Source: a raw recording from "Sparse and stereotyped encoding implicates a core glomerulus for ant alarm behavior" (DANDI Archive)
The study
The authors image odour-evoked calcium in the antennal lobe, the brain's first smell centre, of living clonal raider ants (Ooceraea biroi). They ask how alarm pheromones are represented across its glomeruli and how alike this is between individuals.

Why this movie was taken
It is one of many recordings, from the unilateral alarm pheromone set; other recordings use other alarm pheromones, general odorants or paraffin oil (negative control). A worker 92-99 days into adulthood (clonal line B; ie1-DsRed, ObirOrco-QF2, 15xQUAS-GCaMP6s) received the alarm pheromone 4-methyl-3-heptanone (12%) from 2.3 to 7.3 s. GCaMP6s in olfactory sensory neuron axons brightens as calcium rises. Right antennal lobe; stated orientation up lateral, right anterior, but the picture may be rotated or mirrored. Left panel: fluorescence, dim planes brightened. Right panel: largest dF/F among planes against the first two volumes, black 0% or less to white +189%; falls are not shown, and movement or depth drift can cause speckle, patches or bright edges. Two-photon maximum projection of 8 of 33 planes (35-140 µm deep, 15 µm apart), so depth is lost and intervening planes are absent. Sideways shifts corrected; bleaching not. 40 volumes, about 1.2 s apart, 0-47.18 s; 0.385 µm per pixel.

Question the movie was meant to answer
Does fluorescence in the antennal lobe change around the odour pulse, and if so where, when and for how long?

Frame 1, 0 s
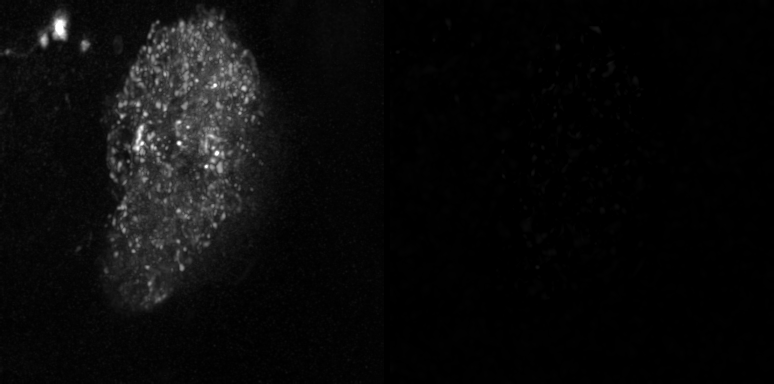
The antennal lobe is at rest here, about two seconds before the alarm pheromone arrives. Its labelled parts are the axons of Orco-expressing olfactory sensory neurons, which run in from the antenna and end in glomeruli. In insects generally, neurons sharing an odorant receptor converge on the same glomerulus, where they excite projection neurons and local interneurons; those partners carry no GCaMP6s here, so the movie reports only the lobe's input. Clonal raider ants have about 500 glomeruli, as known from other work, so an odour can be encoded by which few of them are driven.

When odorant opens the Orco-containing receptor channels, spikes should travel to the terminals, calcium should enter and GCaMP6s should brighten. The pulse of 4-methyl-3-heptanone tests which glomeruli do this and for how long.

For now, resting GCaMP6s fills the elongated lobe with a dim haze and many bright puncta, probably axon swellings or reporter accumulations rather than active sites. A few bright bodies outside the lobe, one near a thin process, are of uncertain identity. The dF/F map is almost black with faint scattered specks, as expected because this volume is part of its own baseline; it shows no focal glomerular activity, but cannot exclude steady spontaneous firing.

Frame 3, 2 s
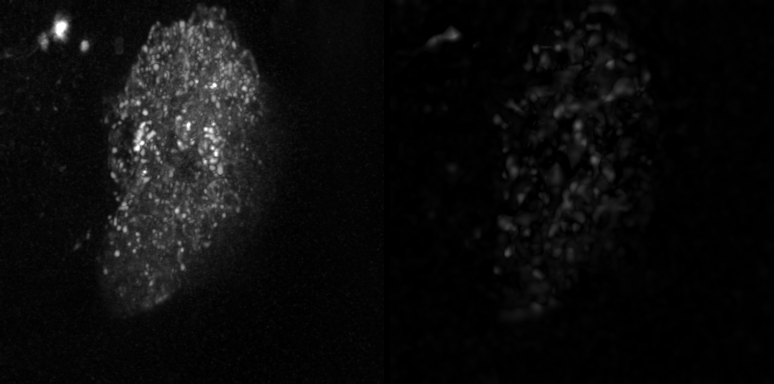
The brain has probably shifted slightly in depth just as the alarm pheromone valve opens, and no glomerulus can yet be said to respond. Across the whole lobe the dF/F map fills with weak, small patches, but the bright body outside the lobe also gains a crescent along its edge. In the fluorescence, the brightest streak of axon material stays put while a few mid-lobe puncta brighten or come into view. A shared change in lobe and outside structures, with different puncta in view, fits tissue moving through the imaging planes better than calcium entering one set of axons.

This volume falls at about 2.4 s, only around 0.1 s after odour onset, so receptor activation and GCaMP6s brightening would have had little time to build. A weak, early sensory input could still hide in the speckle. The movement may come from muscle contraction or haemolymph pumping. A similar jolt at this moment in another ant given isopropanol suggests that it need not be a reaction to the pheromone. A true input should next appear as a compact, glomerulus-sized patch that persists.

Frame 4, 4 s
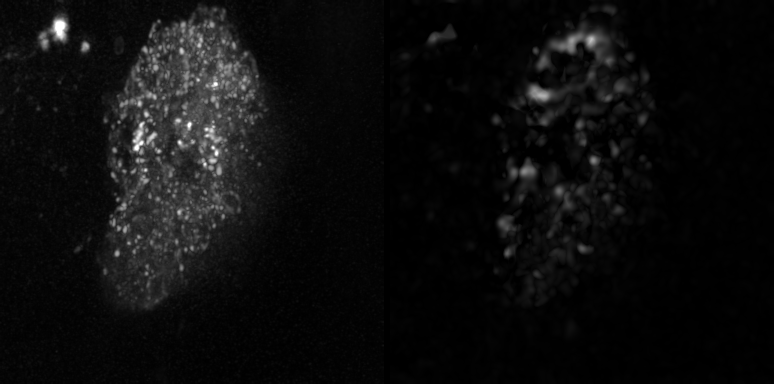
Sensory axons in one compact part of the lobe may have begun to respond to the alarm pheromone, about 1.3 s after the valve opened, but the brain is still moving. The dF/F map now shows a bright patch at the lobe's edge, just inside one end, where the core of the patch has gone from about 24% to 103% above baseline in one volume. A broken arc along that end of the lobe and a smaller pair of patches farther along the same side brighten too.

Receptor neurons firing, with calcium entering their terminals, would explain a compact, glomerulus-sized gain. The arc and the pair are less convincing. They appear together, speckle strengthens across the lobe, and the pattern of puncta has changed again since 2.4 s, all of which fits tissue sliding through the imaging planes. The bright puncta themselves hardly brighten in the fluorescence, so they are unlikely to be active sites. With one volume so far, persistence is untested for every patch.

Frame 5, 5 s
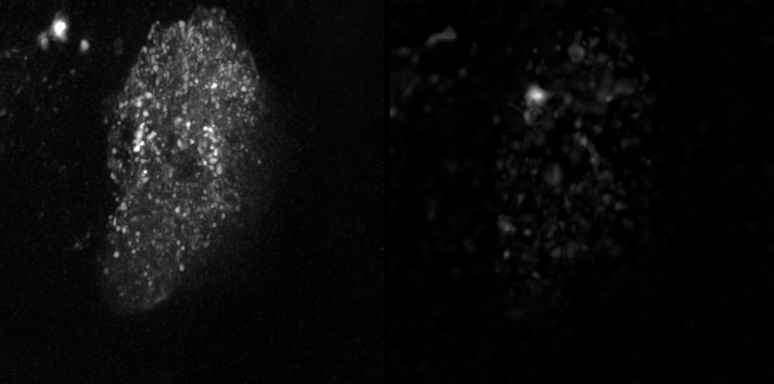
Sensory axons in one compact part of the lobe now carry a convincing alarm pheromone signal, about 2.5 s after the valve opened and with odour still flowing. The patch at the lobe's edge, just inside one end, has lasted into a second volume, becoming rounder and reaching about 130% above baseline at its core. The rest of the lobe's texture has returned almost exactly to how it looked at 2.4 s, when this patch was near 24%. Movement therefore cannot account for most of the rise, whereas receptor neurons that keep firing, with calcium building up in their terminals, can. It may be one glomerulus or a few stacked in depth. A small spot beside it, toward the middle of the lobe, also begins to brighten.

The arc at that end and the smaller pair have nearly vanished as the tissue settled. GCaMP6s usually fades slowly, and losing both within one volume during the pulse fits tissue movement better, although a brief burst cut short by adaptation or presynaptic inhibition remains possible. The rest of the lobe shows only weak speckle, consistent with sparse input.

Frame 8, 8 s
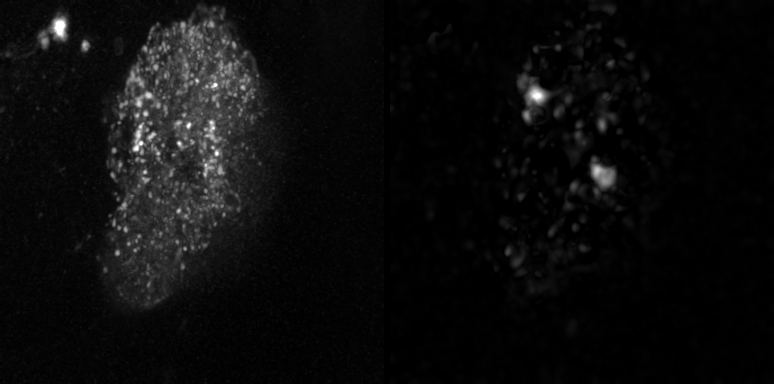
Two main groups of sensory axons now carry the alarm pheromone signal, on different schedules, and a third, smaller one has probably joined them. The first, at the lobe's edge, reaches the top of the dF/F scale about 3.7 s after the valve opened, holds near it, and dims slightly by 8.5 s, about 1.2 s after odour offset. The second, on the lobe's opposite side and farther along, is no brighter than speckle at 4.8 s, about 34% above baseline at 6 s, and still brightening at 94% at 8.5 s. A small spot across the lobe from the first group appears at 7.3 s and strengthens at 8.5 s, following the second group's timing. All hold their place while the crescent on the outside body fades, and the lobe's texture barely changes, which argues against tissue movement.

The patches probably mark glomeruli served by different receptors. The later ones may have less sensitive receptors that need more odorant to build up at the antenna; lingering odorant or slow GCaMP6s could carry their rise past valve closure. The small spot flanking the first patch toward mid-lobe has risen with it since 4.8 s and may be a neighbouring glomerulus. Most of the lobe remains weak speckle, so detectable input is still sparse.

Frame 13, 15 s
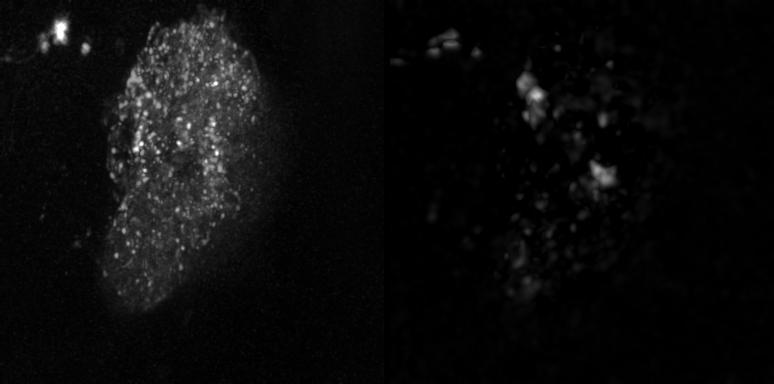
Both main groups of sensory axons stay elevated about 7 s after the alarm pheromone valve closed, so their calcium signal far outlasts the pulse. The first group holds near its peak until about 11 s, so the slight dimming I noted at 8.5 s was not the start of its decay. The second reaches its maximum near 9.7 s and then fades slowly, from about 107% to 74% above baseline. The third, smaller spot across from the first group also peaks by about 9 s and fades gently.

GCaMP6-type indicators lose their signal at rates of about 1-5 per second at 20 °C (PMC5138832), so slow indicator kinetics alone probably cannot explain this. Pheromone lingering around the antenna, continued receptor neuron firing or slow calcium clearance could all contribute.

The first group dims at 12.1 s and recovers at 13.3 s, too isolated a dip to be a second response; a brief depth shift is more likely. At 14.5 s it looks weaker as its upper neighbour strengthens, but bodies outside the lobe also gain bright edges. Movement therefore clouds both changes, and neither real decay nor recruitment of that neighbour is established.

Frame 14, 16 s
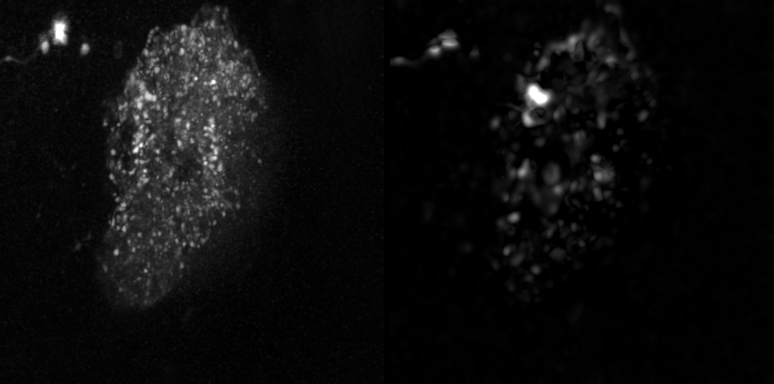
The brain has most likely jolted in depth about 8 s after the alarm pheromone valve closed, so this volume says little about how much calcium the sensory axons now hold. In the dF/F map the first group leaps from about 114% to at least 183% above baseline, its upper neighbour dims, and the second group breaks into faint fragments. At the same time an arc returns along the lobe's end, the smaller pair of patches flares, speckle spreads through the lobe, and the thin process outside it stands out more clearly.

With sampled planes 15 µm apart, a small shift could bring a strongly active glomerulus into a plane and carry another out of it. That would explain opposite changes in the two groups without new firing. A real calcium burst in the first group cannot be excluded, but would need to persist once the tissue settles. The arc and the pair last appeared together at 3.6 s and vanished within one volume; their joint return here is a mark of movement.

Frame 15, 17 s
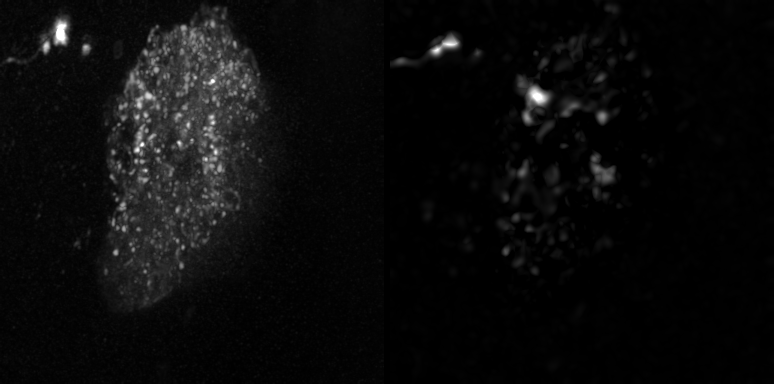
Both main groups of sensory axons probably still hold raised calcium nearly 10 s after the alarm pheromone valve closed, and the brain has only partly settled after its jolt. In the dF/F map the second group looks more compact again in its old place, but it is hardly brighter than one volume ago, at about 47% above baseline, so it has not recovered its level from before the jolt. The arc at the lobe's end fades and speckle thins, which fits tissue moving back toward the sampled planes.

The first group shrinks a little but remains the brightest patch in the lobe. Some of its sudden gain at 15.7 s was therefore probably a depth effect, laid over a real, lasting signal.

Settling is incomplete, because the thin process and body outside the lobe are brighter still. Across the lobe from the first group, a new band appears and the small third spot flares a few micrometres from its usual place. The spot has been present since 7.3 s, so its flare is better read as tissue displaced across the planes than as late input.

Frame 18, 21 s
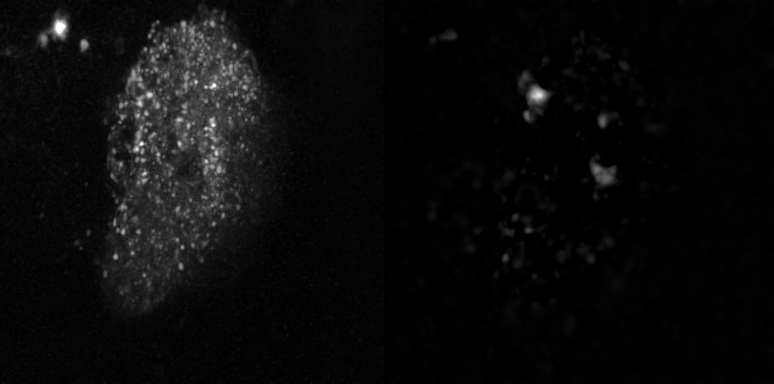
Both main groups of sensory axons still hold raised calcium about 13 s after the alarm pheromone valve closed, and this is now clearer because the brain has largely settled. In the dF/F map the thin process outside the lobe goes dark by 18.1 s, and most of the lobe's speckle has gone by 20.6 s, when the lobe's texture is again about as close to its early appearance as during the pulse. Both patches stay in place, the first about 135% above baseline at its core and the second near 50%.

The first group stays very bright until 19.4 s, then dims as the speckle clears. This fits loss of a depth-related boost, but the onset of calcium clearance could look the same. The arc at the lobe's end flickers back at 19.4 s and goes again, as expected of residual movement.

The band I noted at 16.9 s dissolves within one volume, so it was probably movement. The small third spot persists into the quieter tissue at about 35-40%, close to its level since 12 s. That steadiness makes it a good candidate for a third responding glomerulus with weaker input.

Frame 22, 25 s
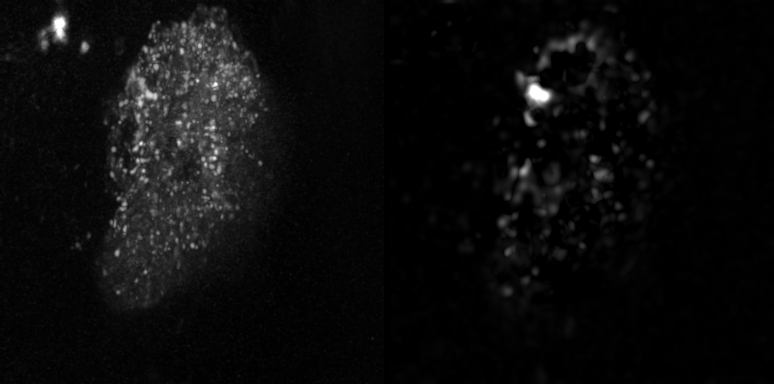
The brain is probably rocking between two depths about 18 s after the alarm pheromone valve closed, so the swings in its two main sensory axon groups do not track receptor firing. In the dF/F map the first group dims at 21.8 s, recovers by 23 s and reaches one of its brightest levels at 25.4 s. The second holds at 21.8 s, breaks up at 23 s, partly re-forms at 24.2 s and fragments again. The speckle alternates too: 21.8 s resembles 24.2 s, and 23 s resembles 25.4 s, when the lobe-end arc returns. Repeating patterns are expected of tissue revisiting the same planes, perhaps through muscle contraction or haemolymph pumping.

The first group shows in both states, never falling below about 90% above baseline at its core, so some calcium probably remains raised there, but its decay cannot be timed. Its rebound makes clearance a less likely cause of the dimming at 20.6 s. The small third spot holds to 24.2 s and then drops sharply at 25.4 s as the tissue shifts. Displacement, fading input or both could explain that, and it does not undo the signal the spot held since the pulse.

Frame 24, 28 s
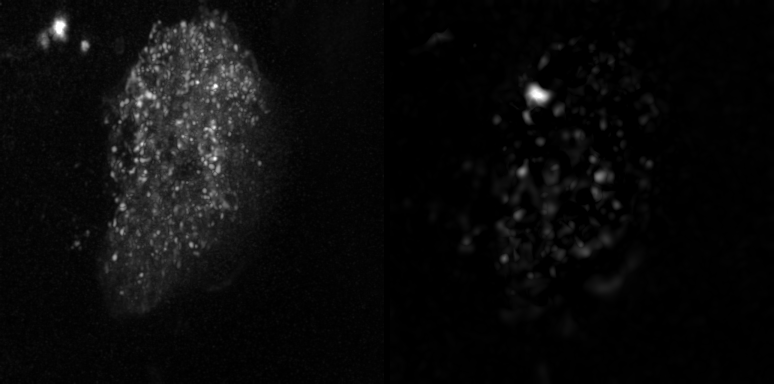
The first group of sensory axons probably still holds raised calcium about 20 s after the alarm pheromone valve closed, because its patch stays in place while the tissue around it changes. From 25.4 to 26.6 s it keeps its brightness in the dF/F map, with the fragmented second group and a weakened lobe-end arc both kept. By 27.8 s the arc has largely broken up and the first group is a little dimmer, while the second group is almost unchanged, a few small bright fragments at about 35% above baseline.

The first group falling together with the arc fits a depth shift better than calcium clearance. The edge of the body outside the lobe reappears, and a diffuse band strengthens beyond the lobe's far margin, with a faint outline there in the fluorescence. Neither looks like glomerular input. My idea of rocking between two depths was too simple: the brain pauses, then probably reaches another position. The second group's remaining calcium therefore stays uncertain.

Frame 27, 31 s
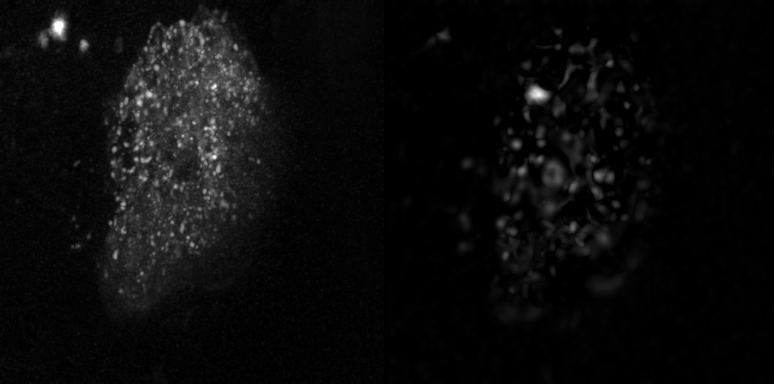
Both groups of sensory axons probably still hold some raised calcium about 24 s after the alarm pheromone valve closed, although the brain is still moving. In the dF/F map the second group keeps its place and modest brightness through every volume from 27.8 to 31.5 s, which makes its residual signal more credible than in my last note. A lasting depth offset could still contribute.

The first group dims at 29 s, flares at 30.2 s and dims again. The lobe-end arc returns only with the flare, while a pale ring in the lobe's middle is clearest in the two dimmer volumes. The ring may be the axon-rich rim of a glomerulus passing through a sampled plane; its alternation argues against late odour recruitment. Rocking between depths, which I called too simple, again explains much of this. Thin strands near the lobe's end at 31.5 s, perhaps axon bundles or glomerular borders, suggest the position is not exactly repeated.

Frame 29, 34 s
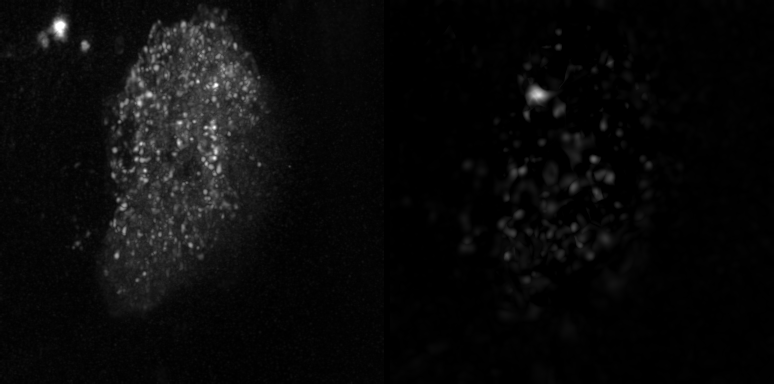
The first group of sensory axons still holds clearly raised calcium nearly 27 s after the alarm pheromone valve closed, and the evidence is better because the brain is settling. In the dF/F map the core of its patch gains slightly at 32.7 s, to about 172% above baseline, then loses about a quarter of that by 33.9 s, while the thin process outside the lobe, the strands near the lobe's end and the mid-lobe ring fade away. The drop probably reflects loss of a movement boost. A signal of about 127% that survives the loss of these movement signs is probably real, although a lasting depth offset could still add to it.

The mid-lobe ring fades in step with those structures, which supports reading it as tissue passing through a plane rather than late odour input. The second group keeps its place but dims, and now barely exceeds the puncta around it. That could be calcium clearing, but the general dimming suggests movement contributed to its earlier brightness, so its residual signal is less certain than I said at 31 s.

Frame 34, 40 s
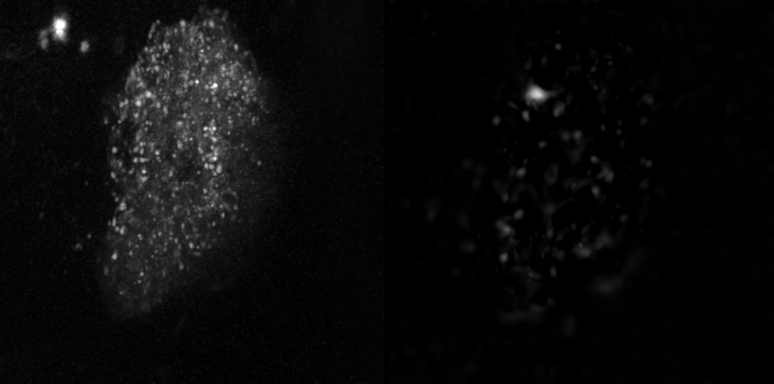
The first group of sensory axons still holds raised calcium almost 33 s after the alarm pheromone valve closed, with no clear decline over this interval. In the dF/F map its patch flares at 36.3 s, but the lobe-end arc and the edge of the body outside the lobe appear with it while the mid-lobe ring nearly vanishes. All of this largely reverses by 38.7 s, so a brief depth shift explains the flare better than renewed firing.

At 39.9 s the lobe's texture is fairly close to that at 33.9 s, allowing a fairer comparison, and the core of the first group is at the same level, about 127% above baseline. It dips to 110% in between, at 38.7 s, but recovers one volume later. Calcium clearance over these 6 s is therefore too slow to detect, or is hidden by an imperfect return.

The second group is now hard to separate from the surrounding puncta, so no residual signal can be claimed there. A weak patch near the lobe's opposite end lasts from 37.5 to 39.9 s, but the band beyond the far margin is also back, making movement likelier than late odour input.

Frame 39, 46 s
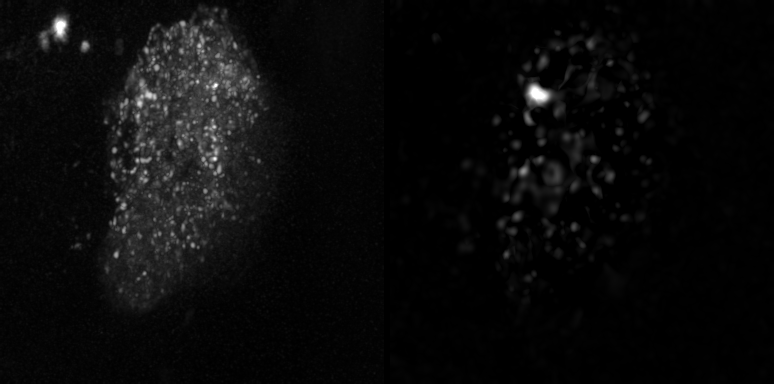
The first group of sensory axons probably still holds raised calcium almost 39 s after the alarm pheromone valve closed, and shows no steady decline over this interval. In the dF/F map its patch brightens at 42.3 s, settles for two volumes at about 145% above baseline, a little above its 39.9 s level, then flares at 46 s. Strands near the lobe's end and wider speckle strengthen with the flare, while the band beyond the far margin disappears, so a depth shift again explains it better than renewed firing.

The mid-lobe ring is clear during this flare, although it nearly vanished during the one at 36.3 s. The ring is therefore not a reliable guide to tissue position.

The second group does not re-form as a distinct patch, and the weak patch near the opposite end has faded by 42.3 s. Lingering pheromone or prolonged firing could sustain the first group, but a lasting depth offset may contribute.

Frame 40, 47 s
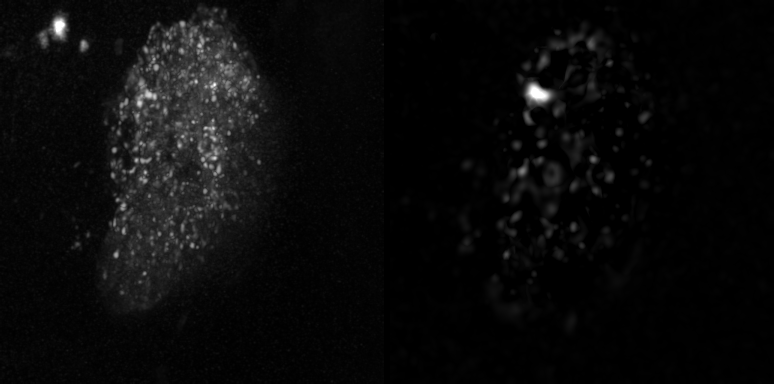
The first group of sensory axons probably still holds raised calcium as the recording ends, nearly 40 s after the alarm pheromone valve closed. In the dF/F map its patch keeps its place and about the brightness it reached at 46 s. The strands near the lobe's end and the mid-lobe ring also persist almost unchanged, so the brain has probably paused near one depth. That makes a held depth offset likelier than renewed firing: since about 13 s the patch's rises and falls have closely followed those of the lobe-end arc. Beneath those swings, however, its core has not dropped below about 90% above baseline since 4.8 s, in any tissue position.

The second group does not return. Over the whole movie, the best-supported odour response is therefore sparse: one axon group rising during the pulse and never clearly returning to baseline, a second rising later and becoming undetectable by about 40 s, and a small third spot following the second's timing and gone by about 39 s. A repeat of this pheromone in the same ant shows the same three in the same order. They probably mark different glomeruli, but movement leaves their true decay times, and the cause of the first group's persistence, unresolved.

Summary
Olfactory sensory axons bring odour signals into the antennal lobe, where, in insects generally, those sharing a receptor meet in one glomerulus. GCaMP6s reports calcium in these axons only, so the movie shows the lobe's input. At 0 s no focal activity is visible. During the 4-methyl-3-heptanone pulse (2.3-7.3 s), a first axon group at the lobe's edge brightens from 3.6 s and reaches the top of the scale near 6 s. A second, across and farther along the lobe, is faint at 6 s and peaks near 9.7 s at about 107% above baseline. A small third spot appears at 7.3 s and peaks by about 9 s. All outlast the pulse and remain compact in the quieter tissue at 20.6 s.

The brain shifts in depth as the valve opens, strongly at about 15.7 s, and drifts further from its starting position after about 21 s. The second group is hard to separate from surrounding puncta by 40 s. The first patch lasts to 47 s. Its late flares, when it turns from round to elongated, follow the lobe-end arc and so mostly reflect displaced tissue, but its core never falls below about 90% after 4.8 s. Some lasting calcium is therefore likely; its amount is unknown.

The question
The movie answers partly. Yes, fluorescence changes around the pulse, in two compact patches and a smaller third that probably mark different glomeruli; most of the lobe shows no convincing response. The first rises during odour, from 3.6 s; the second appears at about 6 s and, like the third, keeps rising past valve closure. The lobe's texture is nearly the same at 2.4 s and from 4.8 to 8.5 s, so these rises are not movement. The same ant, given this pheromone again, shows the same places in the same order. Sparse input agrees with a related study, in which 4-methyl-3-heptanone drove a median of two to four regions per ant, depending on age (PMC11265976). The frames at 0 and 8 s show the change best, and 21 s supports signal lasting about 13 s after offset. Duration beyond this is unresolved, because the 31 and 47 s frames mix possible calcium with depth shifts. Odour specificity is not tested here, and unsampled planes could hide other responses.

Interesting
1. The first and second groups start at least one volume apart. Their receptors may differ in sensitivity, or presynaptic inhibition may delay the second. I am fairly sure of the order, since it repeats in this ant, less of the cause. Faster single-plane imaging across several concentrations, with odour delivery measured, would test this.

2. The signals persist to about 21 s, longer than GCaMP6s decay usually lasts. Lingering pheromone, prolonged firing or slow calcium clearance could explain it. In Drosophila, one receptor fires for minutes after a half-second pulse of some odorants, while responses to others end in 2-6 s (PMC4735300), so receptors could differ in how long they stay active here too. A depth offset may add to it. I am fairly sure of the persistence, unsure of the cause. Antennal recordings with a photoionisation detector, plus a static fluorophore imaged in denser planes, would separate these.

3. The brain probably moves at about 2.4 s and in later bouts. This could be spontaneous, a reaction to valve airflow, or an alarm-related motor response. A similar jolt at valve opening in another ant given isopropanol argues against a purely alarm-related cause. I am confident of movement, but its link to odour is a guess. Filming the body during randomised pheromone and paraffin oil trials would test it.

